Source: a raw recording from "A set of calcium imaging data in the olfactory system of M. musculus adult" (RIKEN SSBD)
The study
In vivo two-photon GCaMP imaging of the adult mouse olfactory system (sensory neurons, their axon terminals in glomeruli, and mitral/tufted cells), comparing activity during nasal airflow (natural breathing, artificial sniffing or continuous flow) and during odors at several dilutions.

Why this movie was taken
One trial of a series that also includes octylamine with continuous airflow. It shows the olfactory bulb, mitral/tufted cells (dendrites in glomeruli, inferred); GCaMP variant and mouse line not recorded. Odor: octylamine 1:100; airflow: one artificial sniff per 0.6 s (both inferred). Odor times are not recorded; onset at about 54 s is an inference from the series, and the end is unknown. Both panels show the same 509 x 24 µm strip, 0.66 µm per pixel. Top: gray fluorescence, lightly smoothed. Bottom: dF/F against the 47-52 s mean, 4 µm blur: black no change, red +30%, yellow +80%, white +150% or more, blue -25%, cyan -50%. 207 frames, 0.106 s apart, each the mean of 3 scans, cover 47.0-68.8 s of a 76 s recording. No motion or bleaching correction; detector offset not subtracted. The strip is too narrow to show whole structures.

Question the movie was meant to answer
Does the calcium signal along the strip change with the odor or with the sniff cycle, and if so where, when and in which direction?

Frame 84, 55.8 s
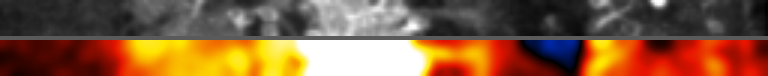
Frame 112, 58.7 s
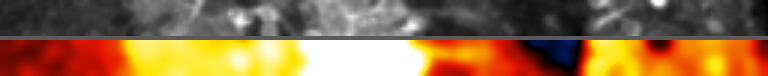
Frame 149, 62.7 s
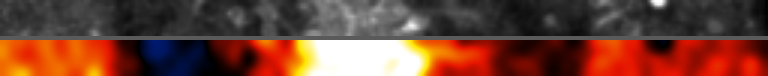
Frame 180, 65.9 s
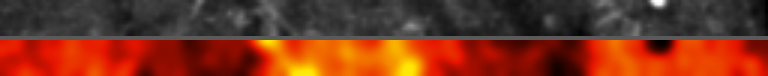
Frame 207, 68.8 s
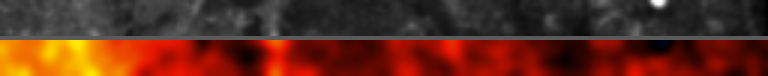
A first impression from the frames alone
Collapse at odor offset followed by a large rebound one to two sniffs later. Seen: the middle territory falls from above +150% to about +30% by 61.6 s, then climbs in two sniff steps to about +175% by 62.6 s and decays again. The kymograph at its border shows the same gap and second bright epoch. The second territory and the bright-body tissue drop below baseline in the same interval, but the second does not rebound. Inference: removal of odor plus release from inhibition could re-excite one glomerulus selectively. A valve-related flow or pressure interruption, or one late odor-laden puff, would explain it without circuit rebound. Notes report a smaller rebound in two of three other trials, so it is variable.

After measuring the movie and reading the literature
A smell's end briefly re-excites one glomerulus
When the odor appears to end, calcium in one strongly responding territory of a mouse olfactory bulb falls for about a second and then rises again for a few seconds, clearly in two of four trials, weakly in a third and not in the fourth; whether the cause lies in the bulb, the nose or the odor delivery was not tested.

The cause could not be tested: there is no valve, odor or airflow trace, no recording of sensory terminals in this glomerulus and no measure of inhibition. Odor end at about 60.5 s is itself inferred from the last odor pulse.

Seen: in the olfactory bulb, the middle glomerulus-like territory responds strongly to octylamine, then falls from about +170% to +30% at 61.6 s. It climbs in sniff-spaced steps to +176% at 62.55 s and decays over several seconds. The rise is 14 times the largest baseline rise in the main movie, three times in movie 24, under twice in movie 21 and absent in 22. That is two clear trials of four, both with periodic airflow, plus one weak and one negative with continuous airflow. Whether airflow mode, trial order or chance explains the difference cannot be told.

The rise is not just the earlier decay reappearing: it exceeds the extrapolation in 15 of 15 fits in main and in 24, and 13 of 15 in 21. All six sub-blocks of the territory share it. Processing is unlikely to create it: the three-scan average is far shorter than the event, the 4 µm blur smaller than the territory, and the baseline is one fixed divisor, so none adds a dip and peak in time. The baseline and unsubtracted detector offset do affect the stated percentages. The strip hides whole structures, and small focus changes are not excluded.

Several measurements limit the first reading. The second territory undershoots in four of four trials without rebounding above baseline, but the bright-body tissue mainly returns to baseline, and the left region stays above it in both periodic trials. A suppression of the whole strip is therefore not shown. Bright-body tissue also rises afterwards, so the second rise is not wholly selective.

Missed sniffs are unlikely: the left region keeps its rhythm in both periodic trials, although its phase shifts by about 0.08 s in main. A late puff is disfavored because the second territory does not answer it, but a weak puff remains possible.

My inferred best account is lingering odor or sensory firing driving this glomerulus again, helped by release from inhibition (about 40%). A wholly peripheral cause is close behind (about 33%), so the proposed mechanism is unresolved.

The nearest paper opened, PMC3578271, already reports OFF responses in 2% of responding glomerular regions and variable rebound firing. What is left as new is one glomerulus showing a strong response, dip and ON-sized second epoch. The source paper could not be read and may plot it. Imaging sensory terminals here, with an odor sensor at the nose, would decide.

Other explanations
1. Peripheral cause only (sensory neurons recovering from adaptation or block while residual odor thins): about 33%. FOR: sniff-stepped, slow decay over 3-5 s, no suppression of the whole strip needed. AGAINST: nothing decisive; no sensory data for this glomerulus.
2. Purely intrinsic or synaptic post-inhibitory rebound in mitral/tufted cells: about 12%. FOR: a dip precedes it. AGAINST: peak about 2 s after the last odor pulse, 2-3 s long, sniff-stepped, and the second territory dips more without rebounding.
3. Late odor puff or valve event: about 11%. FOR: no valve record; peak times nearly fixed (62.3-62.55 s in three trials). AGAINST: the second territory, with peaks of +81 to +128% late in the odor, stays at or below baseline in 4 of 4; a puff below its threshold remains possible.
4. Interrupted airflow: about 2%. AGAINST: the left region keeps its 0.6 s rhythm across the gap in 2 of 2 periodic trials (amplitudes 0.144 and 0.187 at 60.7-62 s vs 0.140 and 0.120 before), and a weak hump occurs under continuous flow in 1 of 2. Counter-evidence: in main the fitted phase shifts from 2.25 to 3.06 rad across odor end (about 0.08 s); it hardly shifts in 24. Flow strength was not recorded.
5. Motion, focus, saturation or bleaching: about 2%. Small focus changes are not excluded, but do not explain a fall and rise of this size confined to the same territory at the same time.

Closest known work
PMC3578271, opened: nearest. In vivo two-photon imaging of mouse bulb reports OFF calcium responses that follow odor offset (latency tracks stimulus length) in 3% of responding juxtaglomerular cells and 2% of 91 responding glomerular regions, and rebound firing in 4 of 7 odor-inhibited cells, variable between cells and trials. Same: offset-linked glomerular calcium rise, variable. Differs: bulk-loaded dye and juxtaglomerular cells, not inferred mitral/tufted GCaMP; categories are OFF, ON or INHIBITED. Left as new: one glomerulus with a strong ON response, a dip and a second, ON-sized epoch, clear in 2 of 4 trials.
PMC8127944, opened by passages: mitral/tufted glomerular imaging that includes 1 s after plume end because inhibition can induce rebound in tufted cells; does not show this event in those passages.
PMC8059884, opened by passages: glutamate input to mitral/tufted dendrites can return slowly to baseline after odor offset or be biphasic; makes an input origin possible; no offset rebound found in the passages read.
PMC6397952, opened by passages: single-unit responses to sniff-to-sniff concentration change; 46 of 49 followed the direction of change; different measure.
PMC5719977, PMC11908152, PMC12236928, PMC4219419, PMC5890244, PMC7073388 opened by keyword: no matching offset rebound in the passages returned.

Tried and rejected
- Gray-panel dF/F used directly: rejected, because the display subtracts a black level and inflates changes; rescaled per region.
- Strip-wide suppression at odor end: my own earlier reading, withdrawn after a check.
- Missed sniffs: rejected in both periodic trials, with a small phase shift in main noted.
- 'One glomerulus selectively': weakened, D and E also rise.
- Rebound merely uncovering the earlier decay: rejected in main and 24 (15/15 fits), mostly in 21 (13/15), untestable in 22, where there is no rise.
- First drift script failed on a library argument; rerun in a check. The x 520-560 window gave unreliable shifts (-2.75 px) during odor, when its contrast changed.
- Literature searches for odor afterimages and sensory-neuron block returned nothing closer.

